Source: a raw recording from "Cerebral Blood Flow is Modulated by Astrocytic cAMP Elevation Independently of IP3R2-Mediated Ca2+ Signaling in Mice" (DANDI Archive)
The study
The authors ask whether a rise in cAMP in astrocytes, which wrap the brain's blood vessels, changes vessel diameter, and whether this needs calcium release through IP3R2. bPAC, a bacterial enzyme that makes cAMP under blue light, was expressed in mouse cortical astrocytes by AAV.

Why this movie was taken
It is one of many recordings, collected to compare bPAC mice with controls, IP3R2 knockouts, startle and whisker stimulation; it was not chosen for what it shows. An awake male C57BL/6j bPAC mouse, 11 weeks, is imaged over somatosensory cortex with a one-photon macroscope. Astrocytes carry Pink Flamindo, which brightens as cAMP rises; vessels are dark and single cells are not resolved. Left: fluorescence, fixed contrast. Right: smoothed change from the first 18 s (mid-grey none, white brighter, black dimmer; limits ±17.6%). Blue light is on from 18.9 to 19.9 s; the even flash then is light leaking into the camera. The clip is an excerpt of a longer recording, 0 to 119.2 s, 150 frames about 0.8 s apart, each averaging four raw frames. Blood volume, movement and bleaching also change brightness; motion and bleaching are uncorrected. Scale unknown; the view may be rotated or mirrored.

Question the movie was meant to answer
Does the astrocyte cAMP signal change after the blue-light pulse and, if so, when, where and for how long?

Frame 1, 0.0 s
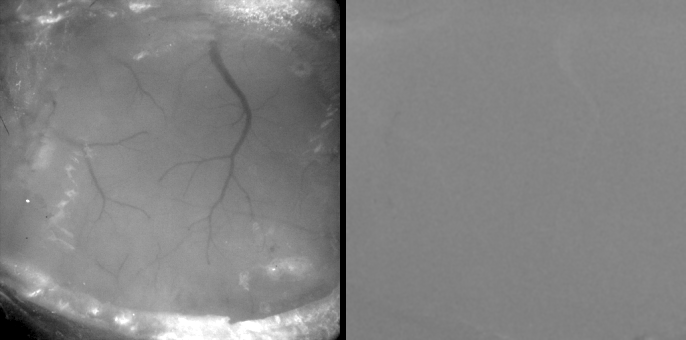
Astrocytes tile this patch of somatosensory cortex and wrap its vessels with their endfeet, which places them between neurons and blood supply. In other work, noradrenaline and other signals acting on Gs-coupled receptors make astrocytes produce cAMP from ATP, and phosphodiesterases break it down. Here bPAC bypasses the receptors: blue light should switch on cAMP synthesis directly, and bPAC is known to stay active for some seconds after the light ends. The experiment asks whether the resulting rise, reported by Pink Flamindo, goes on to change vessel diameter. Haemoglobin absorbs light, so the surface vessels stand out as dark branching trees, one thick trunk tapering into finer branches, against the pooled glow of many unresolved astrocytes. The frame alone does not tell artery from vein.

The astrocytes are now at rest, about 19 s before the pulse. Their Pink Flamindo signal sits close to its baseline average across the cortex, with no local hot spot, so cAMP synthesis and breakdown are probably near balance. Even glow does not mean zero cAMP. A very faint brighter trace follows the upper trunk; this probably reflects slightly less blood there or a small brain shift rather than cAMP in the astrocytes around it.

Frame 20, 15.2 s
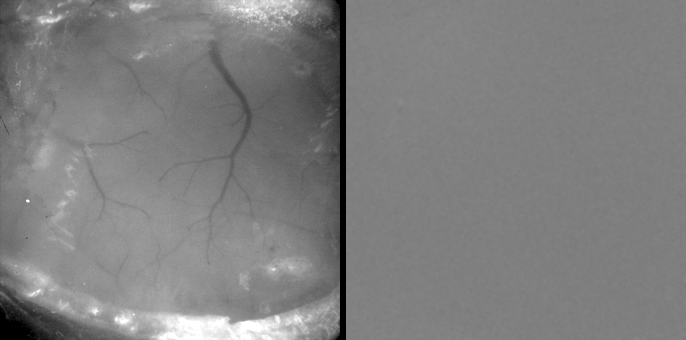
The astrocytes stay at rest up to about 4 s before the pulse: Pink Flamindo shows no sustained rise and no spreading patch, only shifts within about 1% that come and go within seconds. Because these frames help define the baseline, their average has to sit near zero. What is informative is that no frame strays far from it, so any spontaneous cAMP change in this awake mouse is too small or too local to show in the pooled signal.

The blood vessels are less still. The main trunk was slightly brighter than its average at first, darker at 2.4 s, along with part of the neighbouring tree, then near neutral, with weak bright traces at 8.0, 10.4 and 13.6 s. The tissue between vessels tends to move the same way, dimming at 2.4 s and brightening at 10.4 s, so one cause probably drives both: small swings in blood content or diameter, as in the slow vasomotion known from awake cortex. Brain movement could contribute, though the view hardly shifts. Astrocyte cAMP is an unlikely cause, since it should not rise and fall this fast or show in the vessels themselves.

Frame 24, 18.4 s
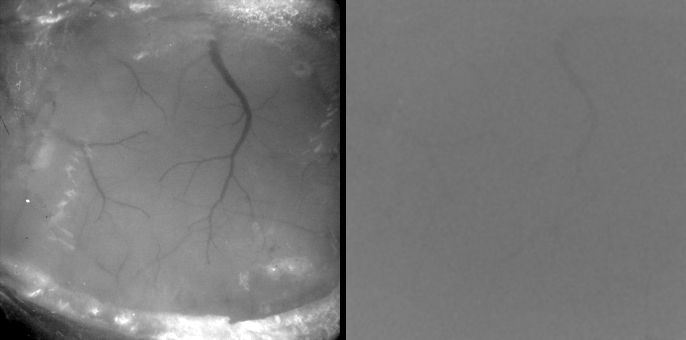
The blood vessels begin to shift just before the blue light, and the astrocytes still show no cAMP rise. After staying near neutral, and marginally brighter at 16.8 s, the trunk and parts of the neighbouring trees darken faintly at 17.6 s and more clearly at 18.4 s, while the tissue between them dims slightly too, by perhaps 1 to 2%. Fine side branches also stand out better.

More blood in surface vessels and in the unresolved capillaries would do this, because extra haemoglobin absorbs light from the astrocytes. A brief arousal or movement of the awake mouse could drive such a filling, but a small focus shift is also possible. A fall in astrocyte cAMP would dim the tissue, yet would not readily make the vessels darken more than their surroundings.

Because this dimming precedes the pulse, bPAC cannot have caused it, and vascular changes continuing straight afterwards should not automatically be credited to cAMP.

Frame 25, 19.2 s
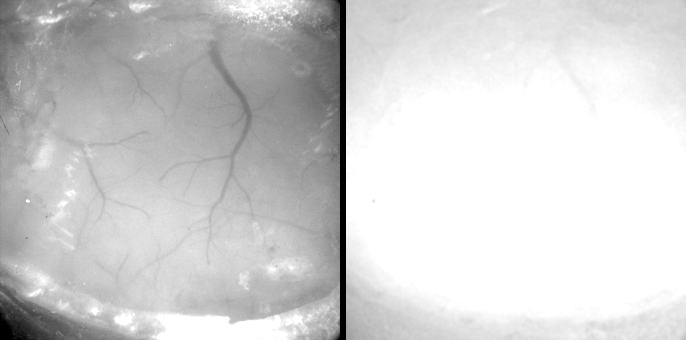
Astrocytes expressing bPAC are now receiving blue light, so the enzyme's flavin-bound sensor should be absorbing photons and its catalytic domain starting to turn ATP into cAMP. This frame cannot show that synthesis: the whole field jumps past the display limit within one frame, which fits light leaking into the camera rather than cAMP building up cell by cell. Pink Flamindo is built on mApple, and blue light can briefly alter related red proteins, so part of the jump could also be a direct effect on the sensor.

The jump is strongest over central cortex and weaker toward the window edges. If this follows the illumination, central astrocytes receive the larger dose, so a later central cAMP peak need not mean they are more responsive.

The upper trunk brightens less than the tissue beside it, probably because haemoglobin absorbs blue light strongly. Whether the earlier vascular darkening continues is hidden by the flash.

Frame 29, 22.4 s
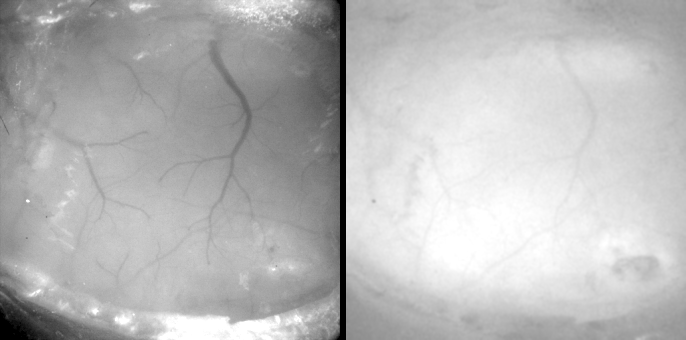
Astrocytes have probably raised their cAMP by 20.8 s, within about a second of the light ending: Pink Flamindo stands about 16% above baseline over central cortex when light no longer leaks into the camera. Blue light acting on the mApple-based sensor itself is now an unlikely cause. In two control mice from this study given the same pulse, the signal was back within 1% of baseline by 20.8 s, and in HeLa cells blue light barely changed Pink Flamindo without bPAC (PMC5544736). bPAC is fast enough: in neurons, cAMP-gated currents peaked about 1.2 s after a brief flash began (PMC8522238).

The rise is strongest over the lower central cortex and weaker toward the window edges. Its map closely follows the resting glow, so more sensor or less background light there probably explains much of the pattern, and it need not mean more cAMP. The signal slips to about 15% by 22.4 s.

The trunk and its branches brighten less than the tissue, and their contrast grows between 20.8 and 22.4 s. They may be filling or dilating, continuing the darkening that began before the pulse, and extra blood could also be starting to dim the tissue.

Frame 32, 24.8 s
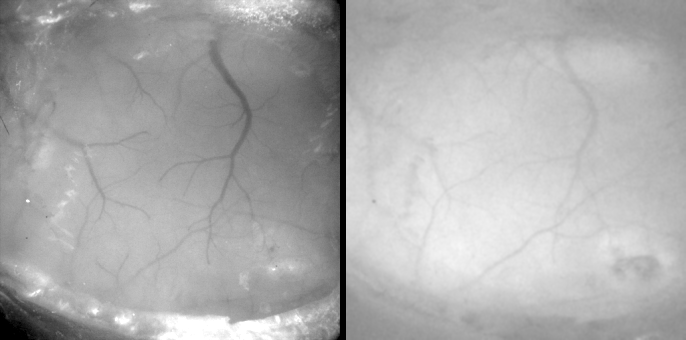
The surface vessels are probably filling or dilating, about 3 to 5 s after the blue light, while the astrocyte signal over central cortex falls from about 15 to 12% above baseline. The trunk, its side branches and the neighbouring trees stand out progressively from the tissue in the change map. If the vessels had merely brightened less than the astrocytes around them, their contrast should fade as the tissue dims. It grows instead, which supports extra haemoglobin.

The clearest change is in a slender vessel running obliquely across the lower trunk's branches. Its contrast against the tissue, under 1% at rest, has more than doubled, whereas the trunk's has grown by about a sixth. It could be an artery, since arteries usually dilate most, but its type is unproven.

Filling capillaries probably cause part of the tissue's dimming, so the fall need not mean that cAMP is already being cleared: in a second recording of this mouse, in which the slender vessels darkened less, the signal held near 12 to 13% over these seconds. Blue light alone can dilate arteries in mice without any opsin (PMC5290324), but two control mice given this pulse showed no lasting vessel darkening. Astrocyte cAMP is therefore a plausible driver, although arousal and the shift that began before the pulse remain possible.

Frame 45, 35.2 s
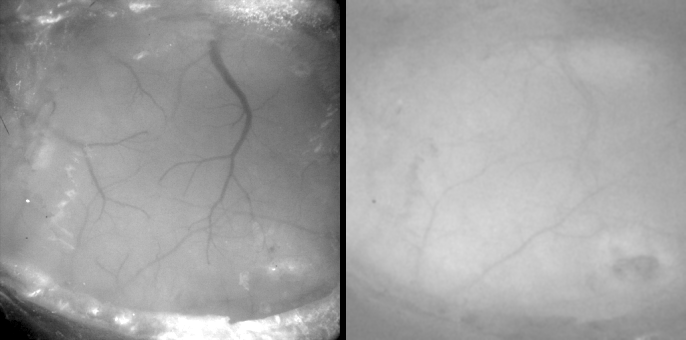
Astrocyte cAMP probably stays raised 15 s after the blue light: Pink Flamindo is still about 9% above baseline over central cortex and 11% over its lower part, with no spreading patch. The decline is uneven, dipping to about 11% centrally at 25.6 s, rebounding to 13% at 27.2 s and stepping down at 30.4 s. Two control mice given the same light stayed within 2% of baseline over these seconds, so blue-excited mApple relaxing in the dark does not explain the tail. Phosphodiesterases clearing cAMP as bPAC switches off would fit.

Blood shapes the steps. The trunk and its branches are darkest at 25.6 and 30.4 s, when the tissue dips, and fade around 27.2 s as it rebounds. The vessels then diverge. By 35.2 s the trunk's darkening has roughly halved, while the oblique vessel and a slender vessel in the neighbouring tree, which weakened only briefly near 28 s, are almost as dark as at 24.8 s. Brighter astrocytes could by themselves deepen a vessel's contrast, but that should affect the thick trunk most. Separate vessel types are more likely, perhaps arteries that stay dilated and a vein whose blood content fluctuates, as in vasomotion.

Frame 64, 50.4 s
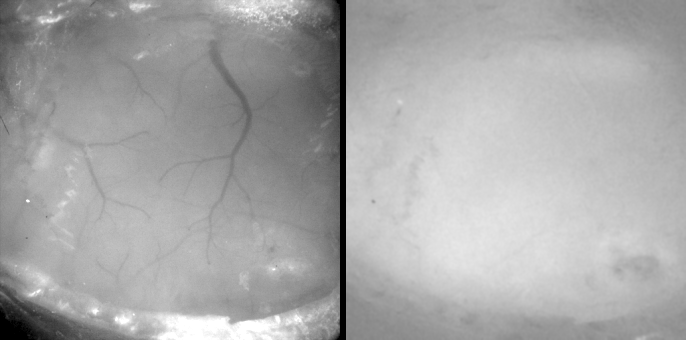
Astrocyte cAMP probably remains high 30 s after the light. Pink Flamindo over central cortex has stopped falling: it swings between about 8 and 11% above baseline from 35 to 50 s and by 50.4 s is a little brighter than at 35.2 s. Two control mice given the same pulse stayed within about 1% of baseline over this period, so the plateau depends on bPAC and is not a slow change in the sensor. Continuing synthesis or slow phosphodiesterase clearance could sustain it.

Blood volume probably produces the swings. The tissue dips around 46 to 47 s as the trunk and slender vessels darken, and rises again as they fade. The trunk is back to its resting contrast by 43 s, darkens at 46.4 s, then turns brighter than the tissue at 48 to 50 s. The oblique vessel is dark at 35 to 38 s, weaker by 43 s, dark again at 46.4 s and close to its resting contrast at 50.4 s. That waxing and waning over roughly 10 s fits vasomotion, laid over a darkening of the slender vessels that has otherwise persisted since the pulse.

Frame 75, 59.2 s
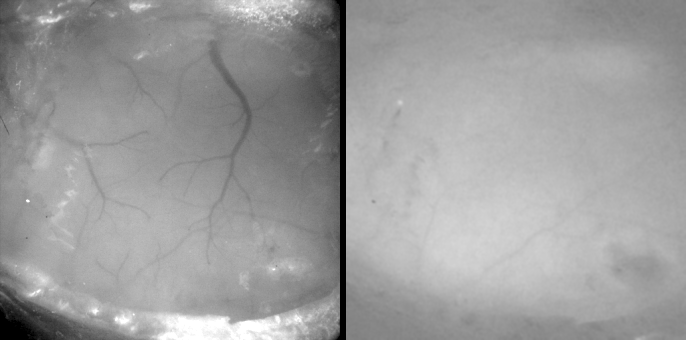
Astrocyte cAMP has probably begun a slow decline: Pink Flamindo holds near its 50.4 s level until about 57 s, apart from a brief dip at 55 to 56 s, then falls by 2 to 3% of baseline. It stays clearly raised about 40 s after the light, near 9% over central cortex and 10% over its lower part. Phosphodiesterases clearing cAMP could produce this decline.

Blood contributes to its timing. The oblique vessel, barely visible at 50.4 s, is distinct by 59.2 s, as is a slender vessel in the neighbouring tree. The trunk turns brighter than the tissue around 52 to 53.6 s and at 56.0 to 56.8 s, then darkens at 58.4 s as the tissue dims. If the capillary bed fills with these vessels, extra haemoglobin would dim the astrocyte glow, but the raised signal outlasts every such swing.

The vessels do not all move together: at 56.0 s the trunk and neighbouring tree are brighter than the tissue while the slender vessels stay darker than at rest. Brain movement is too small to explain this. It fits separate vessel types, perhaps arteries and a vein, riding on another vasomotion cycle.

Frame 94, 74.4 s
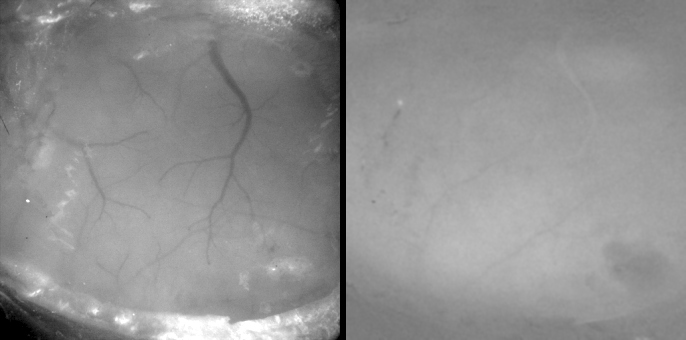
Astrocyte cAMP keeps declining about 55 s after the light: lower central cortex has lost about a third of the elevation it had at 59.2 s, and cortex around the upper trunk has fallen to about 4% above baseline. By about 63 s the central signal was half of what it had been just after the flash. Phosphodiesterases clearing cAMP would fit.

Blood still bends the curve. The glow sinks until 66 s while the slender vessels are dark, lifts by more than 1% at 67.2 to 68.0 s as they fade and the trunk turns bright, then sinks again. Such a rebound is easier to explain by less haemoglobin than by new cAMP.

The vessel classes now separate more clearly. The trunk turns brighter than nearby tissue at 67.2 s, is brightest at 68.0 s and stays bright until it weakens at 74.4 s, with branches of the neighbouring tree brightening faintly alongside. The slender vessels stay darker than at rest throughout and darken again by 73.6 s. Opposite changes lasting several seconds are hard to blame on movement. Arteries may be filling while veins lose blood or carry more oxygenated haemoglobin; vessel identity remains inferred.

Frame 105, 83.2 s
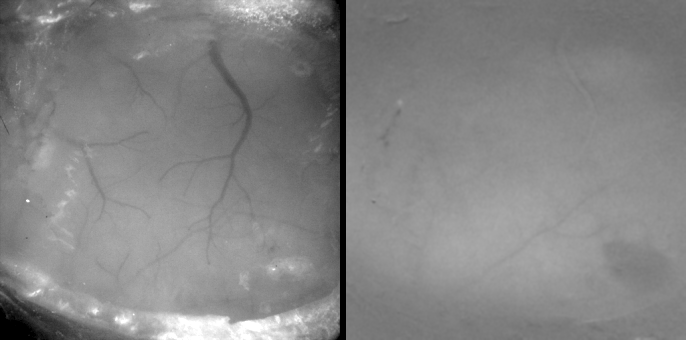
Astrocyte fluorescence resumes its fall after a brief pause. The signal rises slightly to about 76 s and holds to 77.6 s, then drops from 78.4 s, leaving lower central cortex less than 5% above baseline about 63 s after the light. Cortex around the upper trunk is only about 1% above it, and tissue near the upper window edge has slipped below. Phosphodiesterases are probably returning cAMP toward rest, but clearance alone would probably not undershoot. Two control mice drifted about 1 to 2.5% below their own baselines over the same time, so bleaching or slow blood changes are likely contributing, and the end of the cAMP signal cannot be timed precisely from zero.

The slender oblique vessel darkens again at 80.0 s, along with one in the neighbouring tree, as the tissue dims. It then weakens while the tissue stays dim, so vessel filling may deepen the fall but does not explain all of it.

The trunk's brightening nearly vanishes at 80.0 s, returns at 81.6 s and fades again, with paired light and dark edges by 83.2 s. Those edges suggest a very small sideways shift, but such a shift would not brighten the whole width of the trunk.

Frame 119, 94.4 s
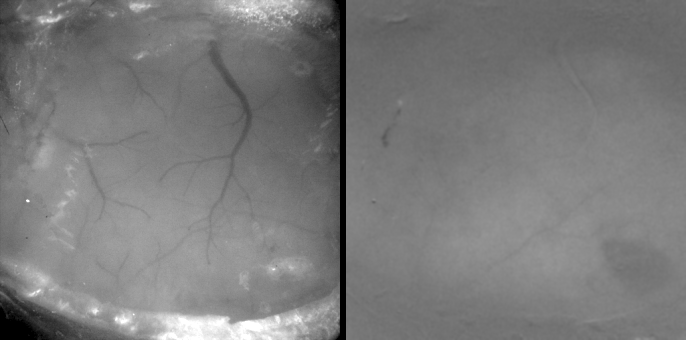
Astrocyte fluorescence continues its slow return toward and past baseline, about 75 s after the light. It drifts down until lower central cortex is only about 2% above baseline, while the cortex around the neighbouring tree and toward the upper window has slipped below it. Phosphodiesterases may still be clearing cAMP, but a spreading undershoot points to an added loss, most likely bleaching or more blood. The bright material near the lower window edge, probably not responsive astrocytes, is also below baseline, and control mice that had no lasting cAMP signal drifted down as well; both favour bleaching. Zero on this map is therefore no longer a reliable resting level. The central excess over surrounding cortex is no safer guide, because it stays near 3 to 4% while the overall signal falls, so uneven bleaching or blood may now be shaping it.

The vessels show no new response. The oblique vessel remains slightly darker than at rest, fading a little around 90 s and returning faintly, consistent with continuing vasomotion. The trunk brightens at 84.8 and around 90 to 91 s and then weakens, with paired edges that still suggest small movements.

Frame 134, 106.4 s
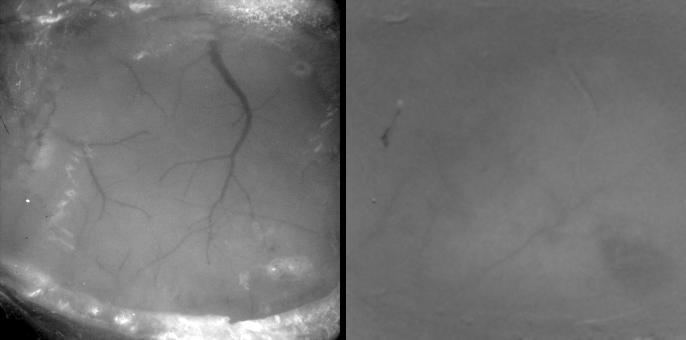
Blood content now seems to drive most of the moment-to-moment change in the astrocyte signal, about 75 to 87 s after the light. The oblique vessel fades and is almost lost at 101.6 to 102.4 s, when the trunk and neighbouring tree also turn brighter and the tissue lifts by 1 to 2%. By 106.4 s the oblique vessel is distinct again, the trunk's brightening has more than halved, and the tissue has dimmed by about 3%. Less haemoglobin followed by refilling would explain this, probably as another vasomotion cycle or a small change in arousal.

The trunk and tree brighten along their lengths together while the view hardly shifts, so movement is a weak explanation, although paired edges remain along the trunk. Here all the vessels change in step, so a whole-network swing in blood content can override any difference between arteries and veins.

Lower central cortex is now about 1% below baseline, while cortex around the neighbouring tree is about 4% below. The central excess persists almost unchanged, so it says little about remaining cAMP; uneven bleaching or blood could produce it.

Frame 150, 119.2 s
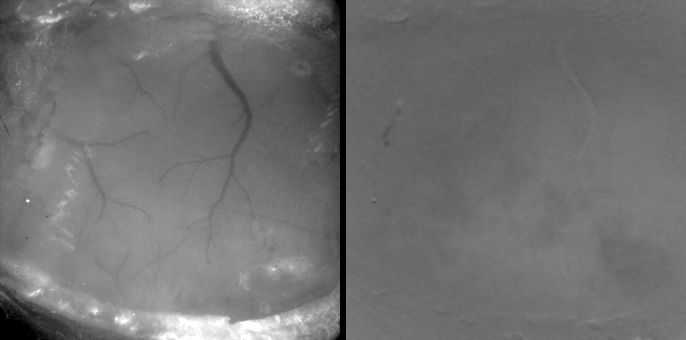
The astrocyte signal settles slightly below baseline across the cortex by about 100 s after the light. Lower central cortex ends about 1.5% below it, and its excess over the cortex around the neighbouring tree is about the same as at 50 s, so that excess does not report remaining cAMP. Control mice ended 2 to 4% below their own baselines, as the central cortex does here. Phosphodiesterases have therefore probably returned cAMP close to rest, with bleaching or slow blood changes supplying the undershoot; a small remainder cannot be excluded.

The oblique vessel weakens gradually and is nearly back to its resting contrast at 119.2 s, while the trunk is faintly brighter than the tissue, most clearly at 111.2 and 118.4 s. The tissue lifts slightly at both moments, so small swings in blood content, as in vasomotion, still mark the signal.

Overall, the movie fits a prompt, widespread cAMP rise, strongest over lower central cortex and fading over roughly 80 to 90 s, with its onset hidden by the flash. Controls given the same light show no lasting rise, which ties the signal to bPAC. The slender vessels' long darkening is compatible with dilation, but this movie alone cannot credit it to cAMP.

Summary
Astrocytes normally balance cAMP synthesis against phosphodiesterase breakdown. Here bPAC adds a light-driven source and Pink Flamindo reports the result. The astrocytes stayed near rest until 17 s; at 17.6–18.4 s the vessels darkened and the tissue dimmed by nearly 2%, before any blue light. The pulse flash filled the field at 19.2 s. By 20.8 s, with the light off, astrocyte fluorescence stood about 16% above baseline over central cortex. It fell unevenly to about 9% by 35 s, swung between 8 and 11% until about 57 s, then declined, crossing baseline centrally near 100 s and ending about 2.5% below it. Clearance by phosphodiesterases probably explains the decline, and bleaching or slow blood changes the undershoot, since control mice drifted down similarly. Blood swings added rebounds, as at 27 and 68 s. The trunk darkened after the pulse, was back to its resting contrast by 43 s and later turned brighter than the tissue. Slender vessels behaved differently: an oblique one more than doubled its contrast by 24.8 s and, apart from a lapse near 50 s, stayed darker than at rest until about 100 s, waxing and waning as in vasomotion.

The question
Yes, with its onset hidden. The astrocyte signal rises during or just after the pulse: the flash at 19.2 s covers the onset, and it is already at its highest post-light level at 20.8 s. It is widespread, with no spreading wave, and strongest over lower central cortex, where the resting glow is also bright, so that pattern may reflect sensor and background rather than more cAMP. It halves by about 63 s, is modest at 83.2 s and, allowing for the drift seen in controls, is near rest by about 110 s. Two control mice given the same pulse were within 1% of baseline by 20.8 s and never showed a lasting rise, whereas three other bPAC recordings, one from this mouse, rose by 10 to 15% with a similar slow decay. A lingering effect of blue light on the sensor is therefore unlikely. Blood volume and bleaching still blur the exact size and end.

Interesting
1. Slender vessels stay darker than at rest for over a minute while the trunk recovers and then brightens. A second recording of this mouse shows the slender vessels doing the same at about half the size, and two controls show no lasting darkening. Arteries may stay dilated while astrocyte cAMP is high, with faster flow leaving less absorbing blood in a venous trunk. Low to moderate confidence, since vessel type is unproven and a brighter sensor, focus or background can alter contrast. Test with two-photon diameter measurements, flow direction and two-wavelength reflectance.

2. Vessels darken and tissue dims about a second before the pulse, which the second recording of this mouse does not show. Spontaneous arousal could be filling vessels, so starting state may shape later responses. Low to moderate confidence, from one event. Test with pupil, whisker and running records, and many randomly timed pulses.

3. A patch around bright material near the window edge lies below its surroundings at 50.4 s and appears broader at 83.2 s, and it recurs in the second recording. It is therefore probably a fixed feature: overlying tissue without sensor, poor expression or injured cortex, with bleaching added. Low confidence in which. Test with no-pulse recordings and histology for Pink Flamindo, bPAC and GFAP.

